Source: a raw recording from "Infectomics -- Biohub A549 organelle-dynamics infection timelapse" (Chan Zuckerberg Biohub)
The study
Live A549 human lung adenocarcinoma cells carrying fluorescent reporters are imaged in 3D over time on Mantis, a combined label-free and light-sheet fluorescence microscope. With this marker, 81 fields each were filmed of uninfected cells (B2), dengue virus at MOI 5 (B3) and Zika virus at MOI 5 (B4).

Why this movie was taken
It is one of many fields collected to record cell and organelle dynamics with and without infection; it was not chosen for what it shows. This well received dengue virus. Left: fluorescence, green = CAAX-mScarlet (plasma membrane), magenta = H2B-IFP (nucleus). Right: label-free phase of the same field, one plane. There are 11 frames, 120 min apart, from 5 h to 25 h after infection (taking the archive's 'hours post perturbation' as the first frame); 0.260 µm per pixel. No channel reports which cells are infected. The fluorescence is a projection that may not span the cells' whole depth, so the panels need not show the same depths. It is shown at gamma 0.7 with fixed contrast, and the brightest parts can saturate. Bleaching, drift and focus are uncorrected. Fields of one well can overlap and are not independent replicates.

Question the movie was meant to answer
What, if anything, changes in the cells' membranes, nuclei and label-free appearance over this period after dengue virus is added, and does it differ from uninfected cells?

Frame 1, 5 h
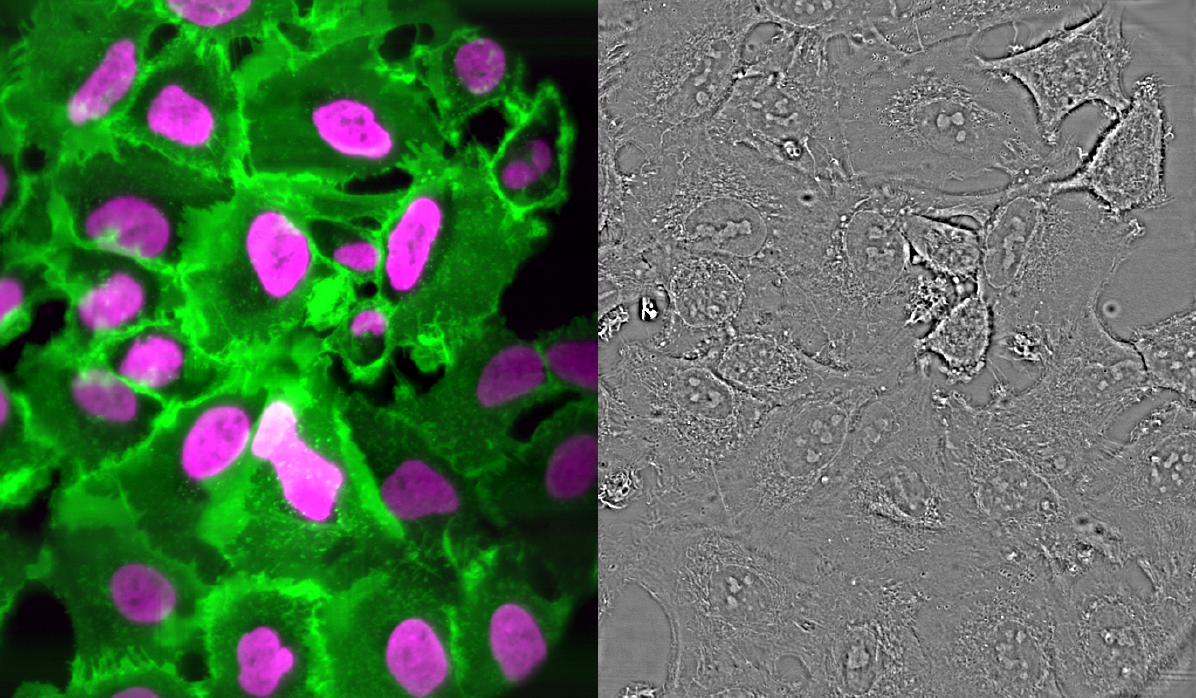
These A549 cells form an almost confluent sheet of flattened lung carcinoma cells, each adhering to the substrate and pushing thin lamellae over or against its neighbours. CAAX-mScarlet, a lipid-anchored reporter, marks the plasma membrane and is brightest where membranes fold, overlap or form the spiky protrusions fringing many cells. H2B-IFP sits in chromatin. Its dark holes match the nucleoli, which phase shows as paired or clustered bodies inside the nuclei, surrounded by granular cytoplasm rich in organelles.

Dengue is known to enter by endocytosis, fuse from endosomes and copy its RNA on remodelled ER membranes near the nucleus. At 5 h it would probably be in early translation and replication, before most progeny are released. Nothing here labels virus, so the movie tests only whether the cells' shape, chromatin or texture changes.

Most cells now look healthy: they are well spread, with smooth interphase nuclei and no evident mitosis. A few are not typical. Small, compact, high-contrast cells border the central gap, one with a crescent nucleus apparently pressed aside by a rounded compartment, next to a membrane-rich clump that may be cell remains. This early, such cells could be ordinary culture stress as easily as infection. H2B brightness varies widely, probably through expression, DNA content or depth.

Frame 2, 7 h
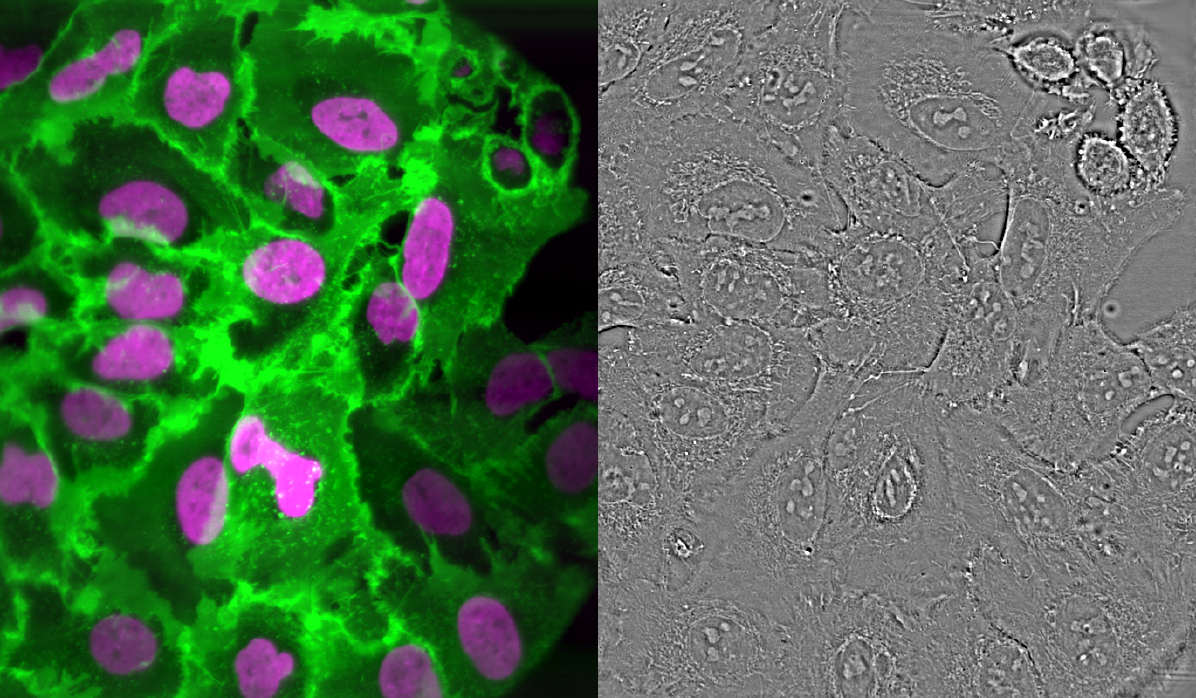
The sheet is closing its central gap: the two compact cells there have flattened and spread, and neighbours have extended lamellae, so only small openings crossed by membrane strands remain. The cell with the crescent nucleus now appears to have a rounder one, and phase resolves nucleoli within this region. This weakens the stress reading in my earlier note; the two were probably re-attaching, perhaps as recent daughters. The membrane-rich clump is no longer there.

At the sheet's upper edge, two polygonal cells have given way to four small, rounded, high-contrast cells. Their pairing suggests two divisions between frames, but no mitotic figure was caught, so retraction or arrival of other cells remains possible.

The brightest nucleus remains irregular and lobed, and phase now shows a compact, ridged body there, perhaps a folded nucleus or early condensation. Most other nuclei keep smooth outlines and clear nucleoli. H2B-IFP is dimmer in many, possibly from bleaching. Nothing yet points specifically to dengue.

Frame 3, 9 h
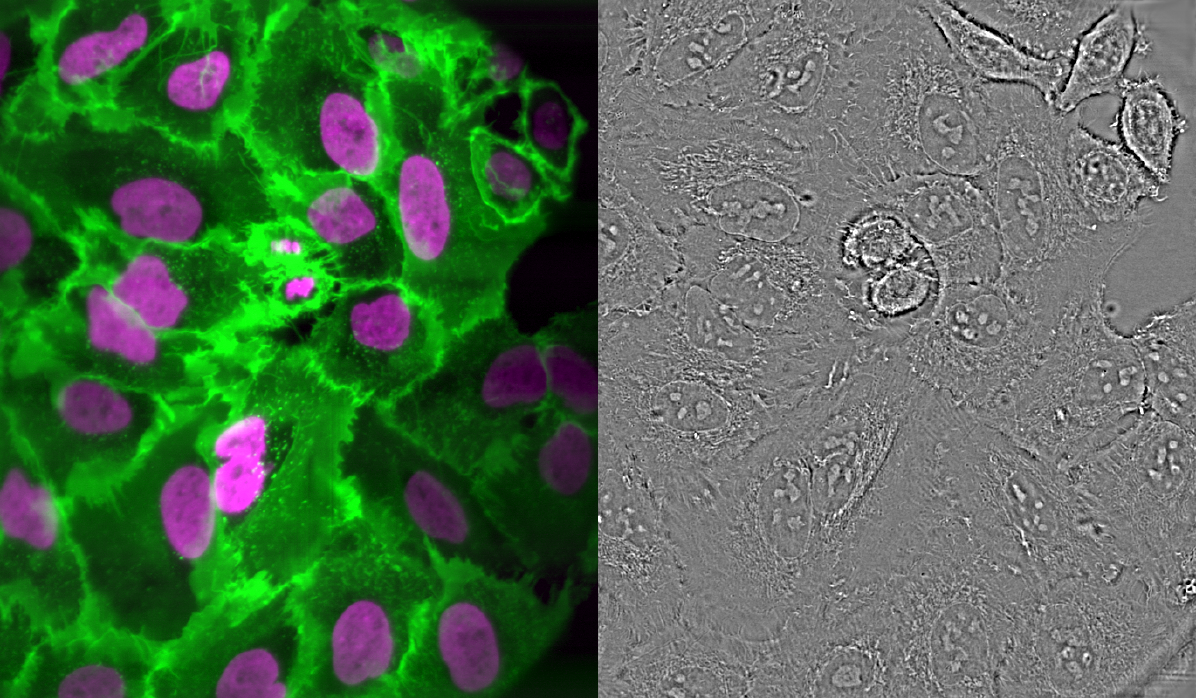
One A549 cell near the centre of the sheet is completing mitosis. The smooth oval nucleus that lay there at 7 h has been replaced by two compact, bright H2B-IFP masses facing each other about 11 µm apart, and phase shows two rounded, touching daughters. This fits late anaphase or telophase with cytokinesis under way. CAAX-mScarlet is intense around the pair, probably because rounding folds the membrane, while the spiky fringe probably includes retraction fibres that keep the cell anchored. The whole sequence fits within one two-hour interval, so divisions can easily be missed between frames.

The four rounded cells at the upper edge have begun flattening, two becoming elongated, so they are viable and re-spreading; that fits recent division without proving it.

The brightest nucleus is now compact and notched with clear nucleoli, which argues against the early condensation I suggested and favours a deformable interphase nucleus.

Some cells in this dengue-treated well are still dividing, but whether this one is infected is unknown.

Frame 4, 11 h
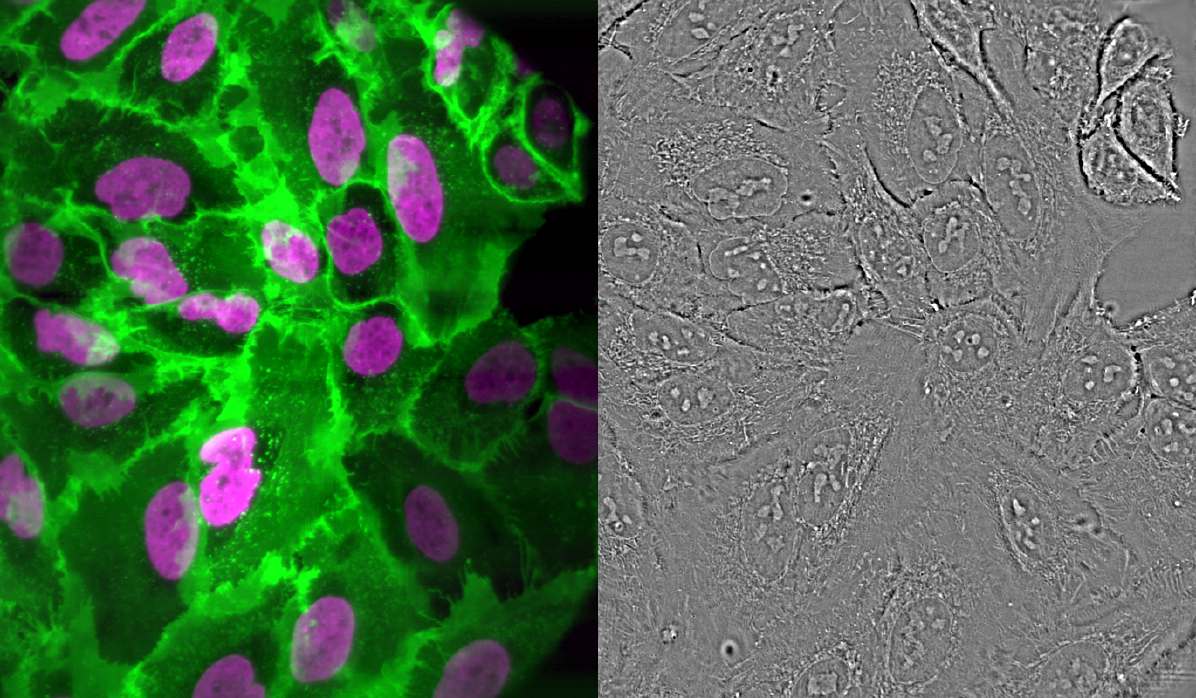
The mother cell that was dividing at 9 h has probably completed cytokinesis and given two viable daughters. The two condensed chromatin masses are gone, and two small, relatively bright H2B-IFP nuclei lie nearby, about 24 µm apart. Phase shows nucleoli in both and flattened, elongated cell bodies, so chromatin has decondensed, nuclei have re-formed and adhesion has been rebuilt within two hours. One nucleus is pinched into two lobes, perhaps squeezed as its cell wedged between neighbours or reassembled unevenly; nothing suggests fragmentation. Identity is inferred, because the separation itself was not caught.

The sheet has made room: the two nuclei that were pressed together beside the division have moved apart, and the small opening beneath the mitotic pair has closed. At the upper edge, some cells are flattening, but a compact, high-contrast cluster remains, so re-spreading there is uneven. One nucleus beside that cluster is already constricted into lobes, without looking condensed.

Dengue, if replicating here, has not prevented this cell from finishing division; whether it was infected is unknown.

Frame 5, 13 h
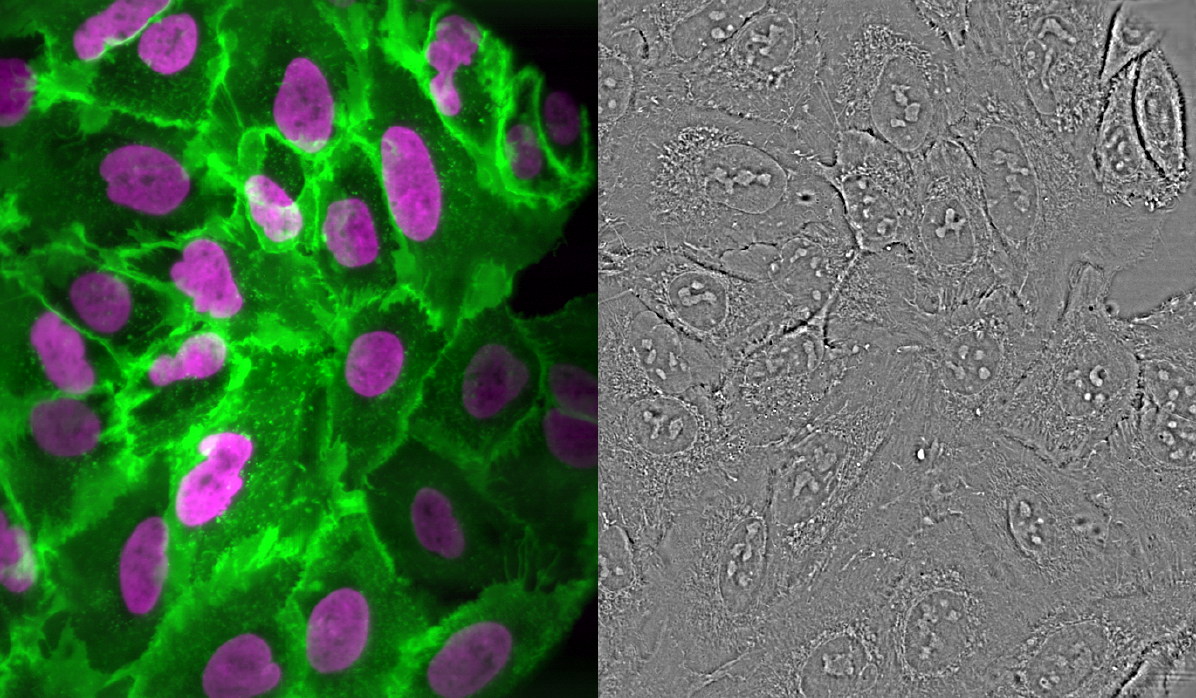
The two probable daughters are moving apart and joining the sheet as separate interphase cells: their nuclei are now about 45 µm apart, up from about 24 µm. The upper one has a sharp CAAX-mScarlet outline and a small compact body in phase. The other nucleus is still pinched into a large and a small lobe, so the shape is not just a brief stage of re-formation. It may reflect confinement or uneven nuclear assembly, and its smooth chromatin still argues against apoptotic fragmentation.

Around them, neighbours rearrange. The nucleus at the left moves roughly 21 µm inward, and the broad membrane-bright zone above the pair resolves into narrower contacts, probably because overlapping lamellae slide apart. Lamellae also advance into the gap at the right, while the compact cluster at the upper edge persists without fragmenting.

No mitosis is visible. Nucleoli and granular perinuclear cytoplasm look much as before, so any dengue replication has not produced a recognisable change here.

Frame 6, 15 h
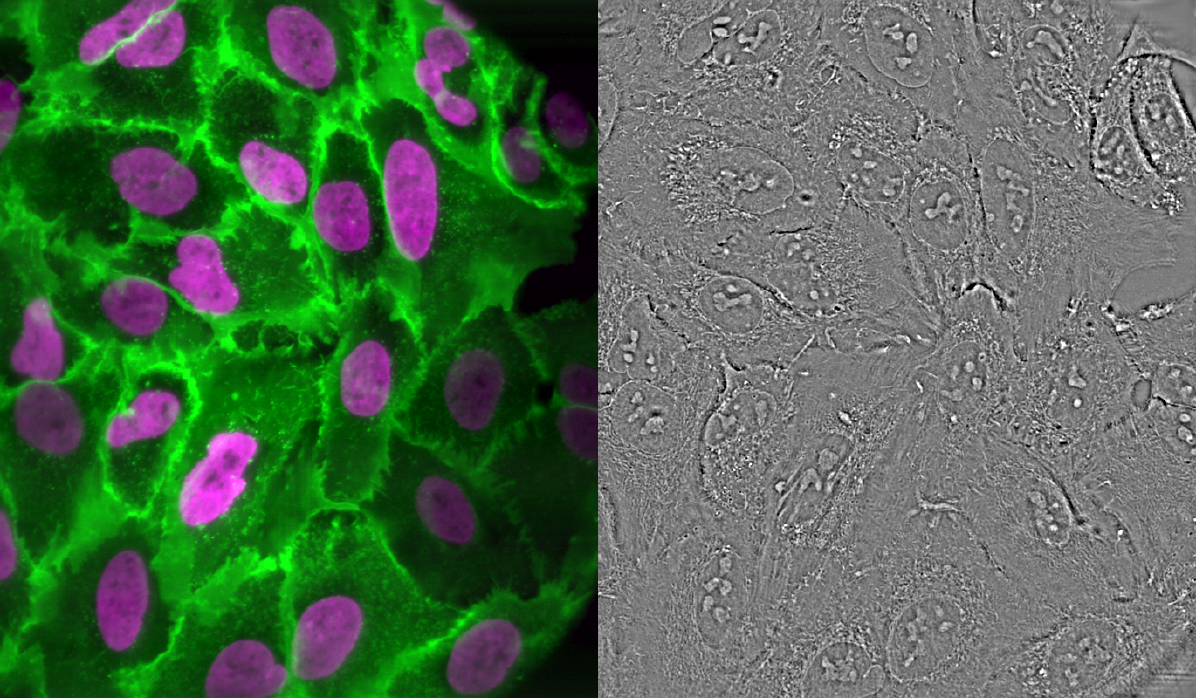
The two probable daughters keep migrating apart and spreading: their nuclei are now about 72 µm apart, up from about 45. The upper nucleus has become a smooth oval, and its cell now fits into the sheet. The lower cell has moved about 19 µm and has a distinct CAAX-mScarlet border. Its nucleus is still indented, but the neck between its lobes is broader, which favours reversible deformation by crowding over a fixed assembly defect.

Behind the lower cell, the sheet has loosened. Where membranes overlapped at 13 h, small openings now lie between cells, crossed by membrane strands that are probably retraction fibres or residual contacts. Neighbouring cells pulling away could open such gaps without any viral effect.

At the upper edge, the nucleus that was already constricted at 11 and 13 h has drawn out into a longer chain of smooth lobes. Phase outlines the lobes as one interphase nucleus with nucleoli, so the chromatin is not visibly condensed. Nucleoli persist elsewhere and no mitosis is visible, so nothing here is specific to dengue.

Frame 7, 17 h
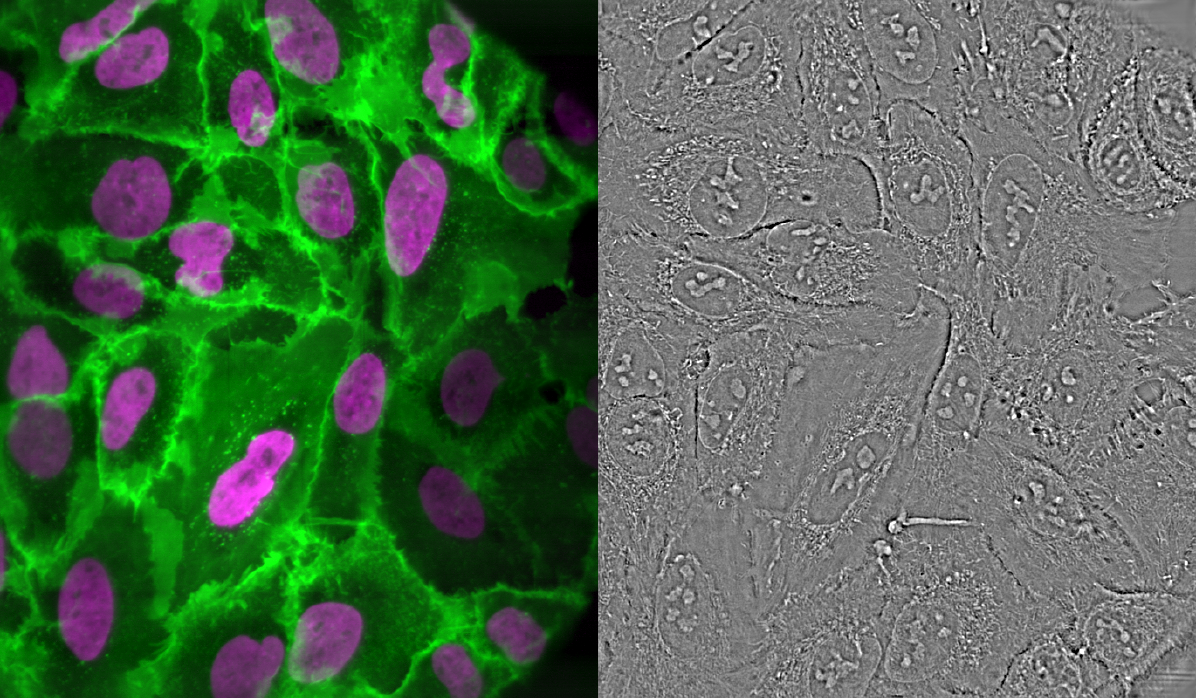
The sheet is healing the openings that appeared at 15 h. The cell with the brightest nucleus has sent a broad, thin lamella across most of that space, and phase shows it as a smooth sheet with a sharp edge. The larger gap at the right has also narrowed. The loosening was therefore transient, consistent with motile cells shifting their contacts.

The lower probable daughter's nucleus is now a smooth, elongated oval, which supports reversible deformation. Its probable sister has moved further, about 84 µm away. The central irregular nucleus has become more deeply constricted, and the lobed one at the upper edge stays constricted without visible condensation.

At the lower right, two smaller nuclei replace one larger nucleus, probably a division missed between frames, though a neighbour could have moved in. CAAX-mScarlet puncta around the brightest nucleus are probably endocytic or secretory vesicles; they have been abundant since the first frame and show no rise here. Nucleoli persist, and no cell is visibly dying.

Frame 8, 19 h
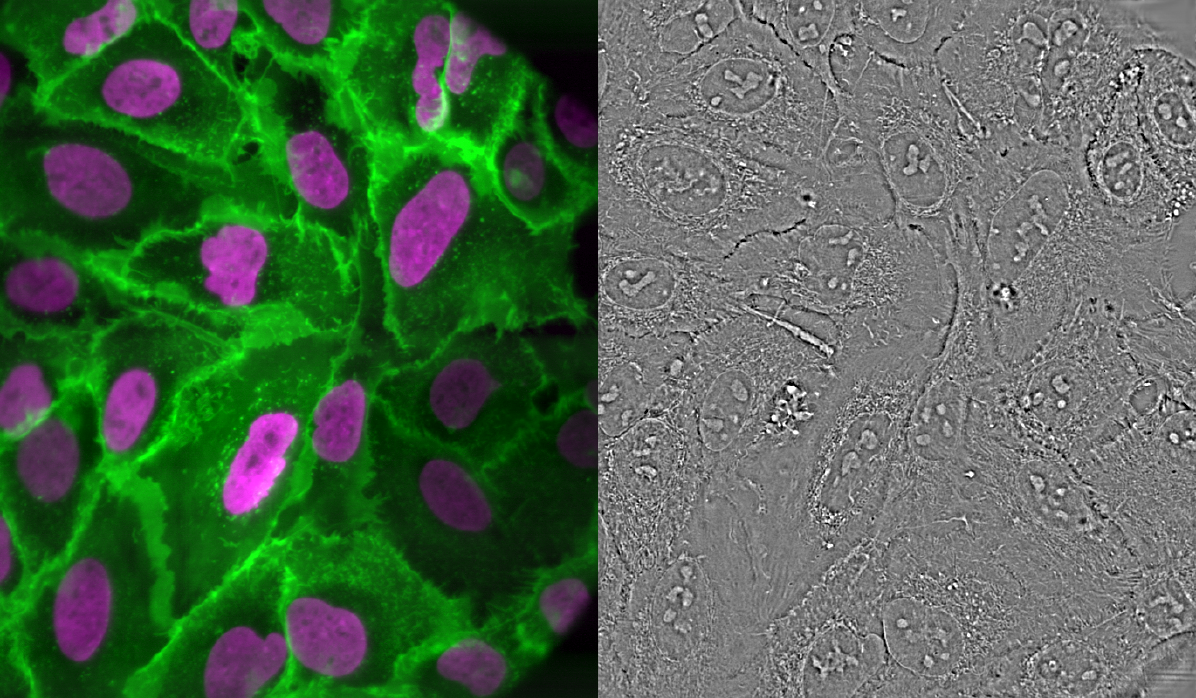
The A549 sheet is trading overlap for side-by-side contacts as its cells keep migrating. Lamellae that lay across several nuclei at 17 h have slid off, leaving narrower CAAX-mScarlet borders, and two nuclei on the left have moved about 13 and 17 µm outward. With more room, the central irregular nucleus has shortened and its waist has widened, though its outline remains lobulated. That favours reversible squeezing over progressive fragmentation.

At the lower right, the probable sister nuclei have separated from about 18 to 28 µm, compatible with my division reading. At the upper edge, a second nucleus now lies beside the lobed one across a membrane border, probably a neighbour moving in; neither looks condensed.

Phase shows a new cluster of high-contrast granules left of the cell with the brightest nucleus. These could be lipid droplets, vesicles or cell remains. A compact right-hand cell has a rounded CAAX patch over its nucleus, perhaps a fold or vacuole. Neither is specific to dengue, and most nucleoli look unchanged.

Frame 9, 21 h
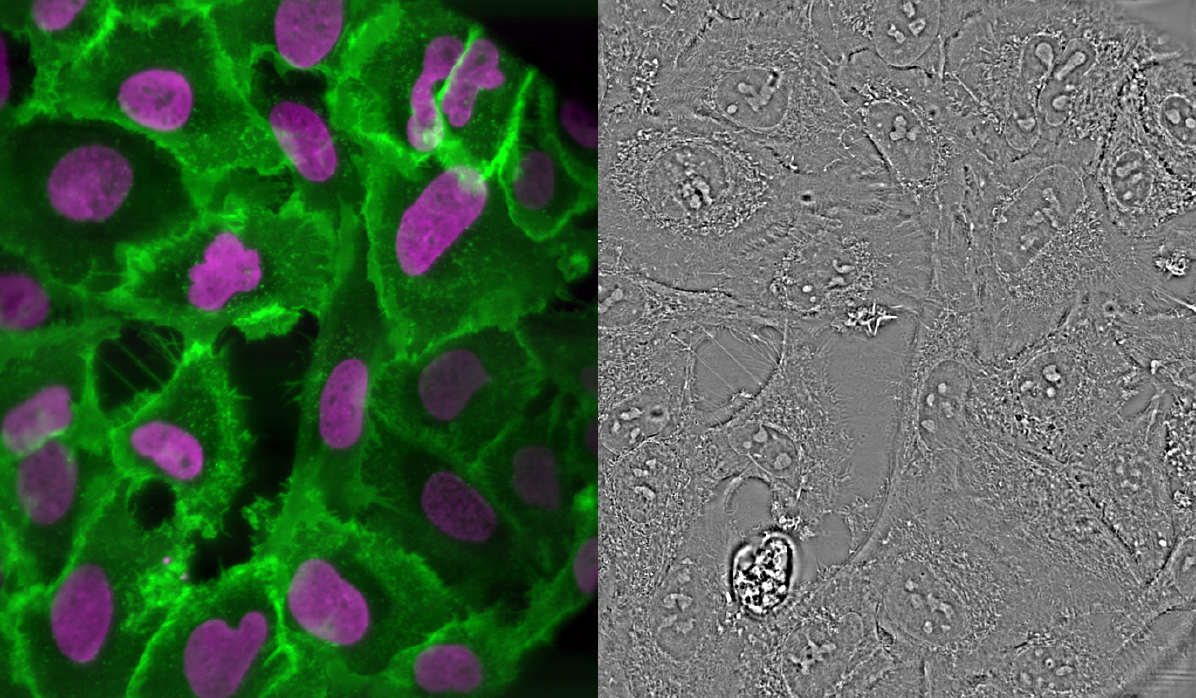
The A549 cell with the brightest nucleus has probably died and torn out of the sheet. At 19 h it was flat, with a broad lamella and clear nucleoli. Now its nucleus is missing, and bare openings up to about 50 µm long lie where it had spread. Nearly 40 µm away, phase shows a compact, very high-contrast granular body, with a CAAX-mScarlet clump and two tiny H2B-IFP specks at the same place. This suggests shrinkage and nuclear breakdown, probably apoptosis. The body could belong to another cell, and some of its chromatin may lie outside the projected depth. Rounding for mitosis would normally leave a large condensed chromatin mass, although a mitotic cell that rises above the projected depth can lose its H2B signal.

The neighbour to its left, the lower of the probable daughters from 9 h, has rotated and shifted its nucleus about 15 µm toward the space, and straight retraction fibres span a second opening.

The central nucleus is more lobed again, so its deformation fluctuates. One death could reflect dengue, imaging stress or ordinary turnover.

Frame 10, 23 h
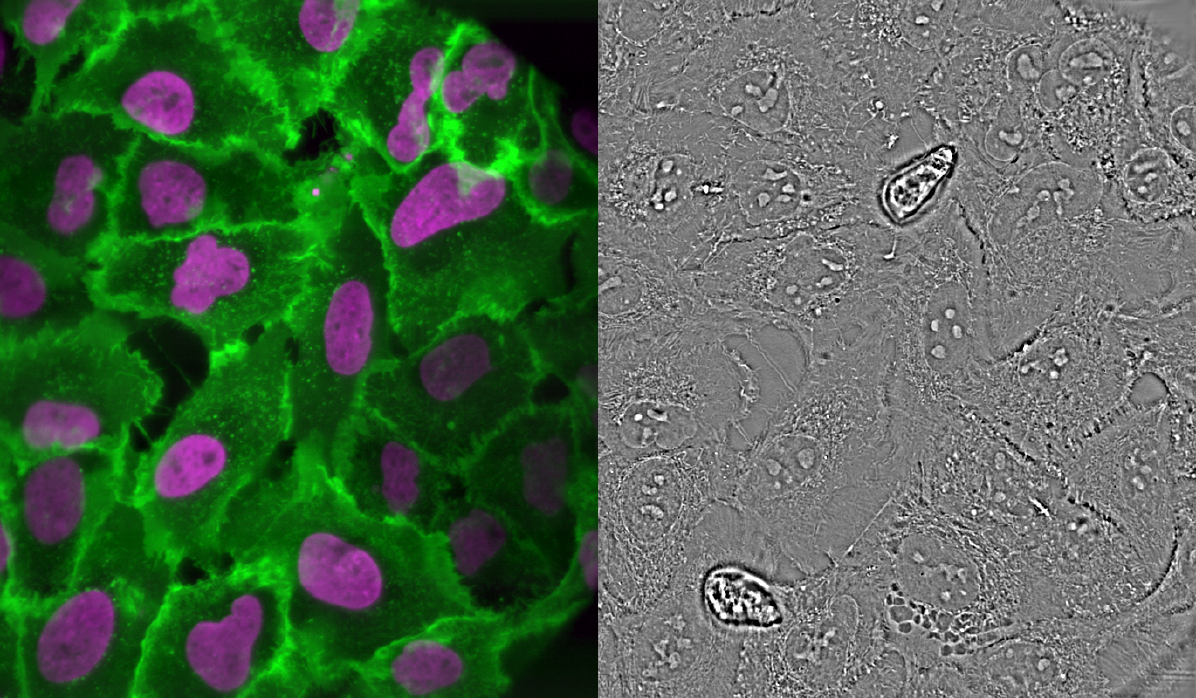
A second A549 cell has probably died. The cell near the upper centre, flat with a smooth nucleus at 21 h, has lost that nucleus. Roughly 11 µm away, phase shows a compact, very high-contrast body with a few tiny H2B-IFP specks, again suggesting apoptotic shrinkage and chromatin breakdown. The first dense body has not re-spread, which strengthens that death reading.

Proliferation probably continues alongside. At the left and at the lower right, a single large nucleus has given way to two smaller ones about 25 µm apart, with nucleoli already visible. These are likely divisions missed between frames, though neighbours could have moved in.

Survivors have also repaired the sheet: the cell left of the larger bare opening has advanced a smooth lamella across it, while the other opening persists. Beside one lower nucleus, phase shows a new cluster of rounded compartments a few micrometres wide, perhaps vacuoles.

Two deaths within four hours could fit late dengue cytotoxicity. In three uninfected fields no spread cell was seen to give way to such a speck-bearing body by this time, but with so few events light stress or ordinary turnover remain possible.

